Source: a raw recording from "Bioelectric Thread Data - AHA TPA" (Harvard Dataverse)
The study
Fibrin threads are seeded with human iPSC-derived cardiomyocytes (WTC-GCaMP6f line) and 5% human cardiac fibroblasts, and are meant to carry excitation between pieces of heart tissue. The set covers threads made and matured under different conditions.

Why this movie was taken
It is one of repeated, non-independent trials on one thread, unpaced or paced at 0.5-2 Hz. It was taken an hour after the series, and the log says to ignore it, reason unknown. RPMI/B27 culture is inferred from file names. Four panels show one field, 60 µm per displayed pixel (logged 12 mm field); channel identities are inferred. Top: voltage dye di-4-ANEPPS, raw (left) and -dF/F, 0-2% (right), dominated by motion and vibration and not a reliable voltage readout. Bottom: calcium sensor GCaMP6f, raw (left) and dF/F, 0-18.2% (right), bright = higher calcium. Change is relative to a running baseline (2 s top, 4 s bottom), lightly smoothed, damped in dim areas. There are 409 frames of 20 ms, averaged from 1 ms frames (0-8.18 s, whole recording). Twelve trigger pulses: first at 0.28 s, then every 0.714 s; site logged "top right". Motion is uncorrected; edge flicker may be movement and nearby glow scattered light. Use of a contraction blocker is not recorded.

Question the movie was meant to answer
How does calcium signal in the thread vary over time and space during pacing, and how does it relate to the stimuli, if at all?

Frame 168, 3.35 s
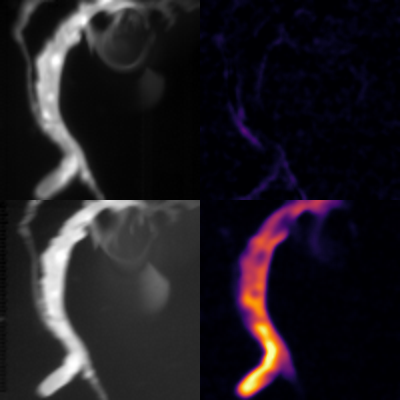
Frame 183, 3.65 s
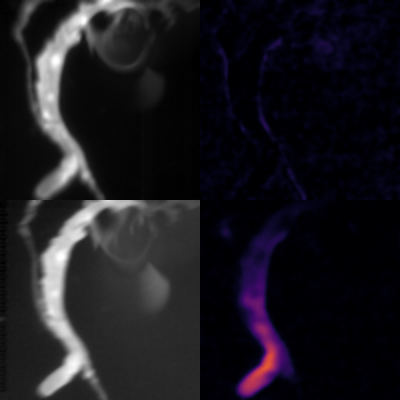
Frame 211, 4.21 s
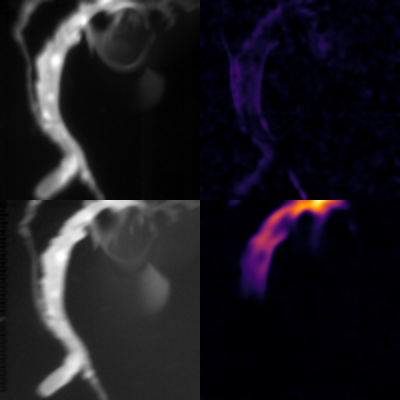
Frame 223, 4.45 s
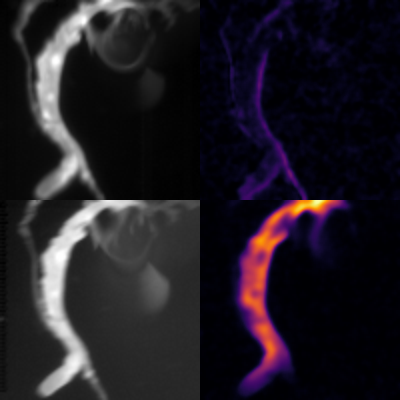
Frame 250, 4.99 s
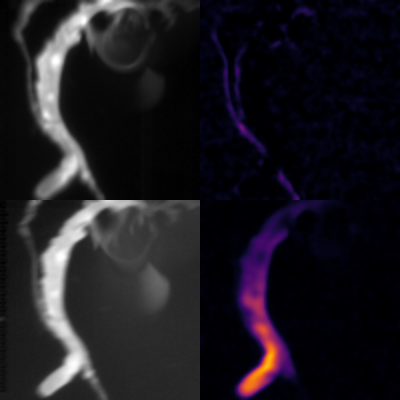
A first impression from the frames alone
A side patch switches from every second pulse to every pulse while the thread stays at every second pulse. The notes record a change of about 1% in this patch. It skipped the 1.71 s pulse, then answered the intermediate pulses at 3.14, 4.56, 5.99 and 7.42 s within about 0.1-0.2 s, while the thread gave no prompt upstroke. This suggests that the intermediate pulses excite some tissue and that block lies between that tissue and the thread, or in the thread's own recovery. The change partway through, at constant pacing, suggests that recovery or coupling near the stimulus was evolving and may have prepared the later pattern break. Connection between patch and thread is inferred, not shown.

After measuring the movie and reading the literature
Side patch follows every pulse before thread does
In one recording of a lab-grown heart-cell thread answering only every second electrical pulse, a small neighbouring patch began to answer every pulse, and after three more pulses that only the patch answered, the thread answered an in-between pulse too.

What cannot be tested comes first: the voltage panel is unusable, no tissue bridge is visible, stimulus strength is not recorded, and no other movie here is in 2:1. So the switch is shown, once, and its cause is not.

The small patch beside the rounded body carries a local calcium signal. It ignores 2 of 2 odd pulses at 0.28 and 1.71 s, then answers 4 of 4 from 3.14 s, and answers 5 of 5 even pulses throughout. The switch is in the raw panel, so the display baseline did not make it, and 20 ms averaging is too short to create transients lasting hundreds of milliseconds. Extra responses are 1.4-2.8% of patch brightness; 278 blank sites average about zero. Motion at 1.71 s, without a response, equals motion at 3.14-5.99 s, with one.

The thread shares none of the first three extra responses. At 7.42 s it answers late and small, beginning at the tip on the patch side and sweeping away. That is a single event.

Meanwhile the thread top's calcium transient narrows on each of five captured beats, from 0.674 to 0.641 s, about 8 ms per cycle. My first estimate, about 16 ms, was inflated by the falling peak. Recovery drifting past a capture limit, first in the patch and then in the thread, is the simplest account, but it is inferred. Two siblings that stay 1:1 also narrow, more slowly (-3.3 and -1.3 ms per beat), so narrowing alone does not mark a switch. The patch's residual calcium was the same at the failed 1.71 s and the successful 3.14 s pulse (0.56, 0.58), and its earlier fall before the switch is seen at two of three levels.

Block between patch and thread is only a possibility. The patch leads the visible tip by one or two frames at most, in 5 of 5 beats after neighbour subtraction but 3 of 5 at 20% rise without it. Two separately stimulated tissues, or a reflection of off-field tissue, fit nearly as well.

In 2 of 2 paced siblings (1.1 and 1.6 Hz) patch and thread both follow every pulse, with narrower thread transients (half-width 0.54 and 0.38 s, a check, against about 0.8 s here). An hour's ageing and the longer effective cycle cannot be separated.

The record does not mention the switch. Tissue near a pacing site following 1:1 beside tissue at a lower ratio is described in PMC3630331. What is left as new is one stepwise exit from 2:1 in an engineered human thread, in a recording the log says to ignore.

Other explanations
1. Two separately stimulated tissues with different refractory periods and no block between them. For: no bridge is visible; in 3 of 3 pulses (3.14, 4.56, 5.99 s) no thread pixel in view has an extra rise; the lead over the tip is barely resolved. Against: the late sweep at 7.42 s starts on the patch side, but that is one event and direct late capture of the tip would look the same. About 40%.
2. The patch is a reflection or refraction, by the rounded body, of off-field tissue. For: it lies on that body's side. Against: compact raw feature with its own timing, present in 2 of 2 paced siblings. It would change the location, not the 1:1 response. About 15%, overlapping the others.
3. Motion, stimulus light or vibration. Against: same motion at 1.71 and 3.14 s, blank sites flat, no step at 2 of 2 earlier odd pulses. Below 2%.
4. Running baseline, smoothing or 20 ms averaging. Against: the switch is in the raw panel and the transients last hundreds of ms. Below 1%.
5. Spontaneous firing, as at three other small spots that flash once each. Against: the patch is locked to 8 of 8 consecutive pulses from 2.42 to 7.42 s, onsets -0.02 to 0.06 s. Below 2%.
6. Changing electrode contact or stimulus strength. Not testable (current not recorded). About 10%.

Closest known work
Nearest: PMC3630331 (opened for passages; canine ventricle). Its discussion states that m:n transitions with m = n at or near the pacing site and m > n far from it occur in cardiac tissue because of refractoriness and block, crediting Gaskell 1882 and later atrial and infarcted-ventricle work. Same: 1:1 near pacing beside 2:1 further away. Left as new: an iPSC-derived thread leaving 2:1 in steps at constant rate, seen once.
PMC4935945 (opened for passages; simulation): 1:1 beside 1:2 at a heterogeneity, block region growing towards the source; it cites dog Purkinje fibres with block moving to the pacing site in 30%. Different: here block is relieved.
PMC6004416 (opened for passages): fibrin microthreads with human stem-cell cardiomyocytes, conduction velocity; the passages shown do not describe 2:1.
PMC5832261 (abstract opening only): action-potential memory model. PMC5570338 (abstract opening only): optical pacing of human cardiomyocytes; no match seen.

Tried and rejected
Phase correlation gave zero shift for every frame and was replaced by a gradient fit checked with a synthetic shift. Fixed-level fall times overstated the drift because the peak falls about 4%, and were replaced by per-beat scaling; the bottom-thread values in a check are meaningless because that site is still rising. At the thin tip (x 70) the width series is not monotonic (0.652, 0.676, 0.659, 0.639, 0.638 s), and the 90% level is noisy at several sites. A search for other field pixels with the same extra responses found only the patch. A search for a partial local response in the thread after 3.14-5.99 s found none. Literature on 2:1/1:1 bistability was searched with no direct match.

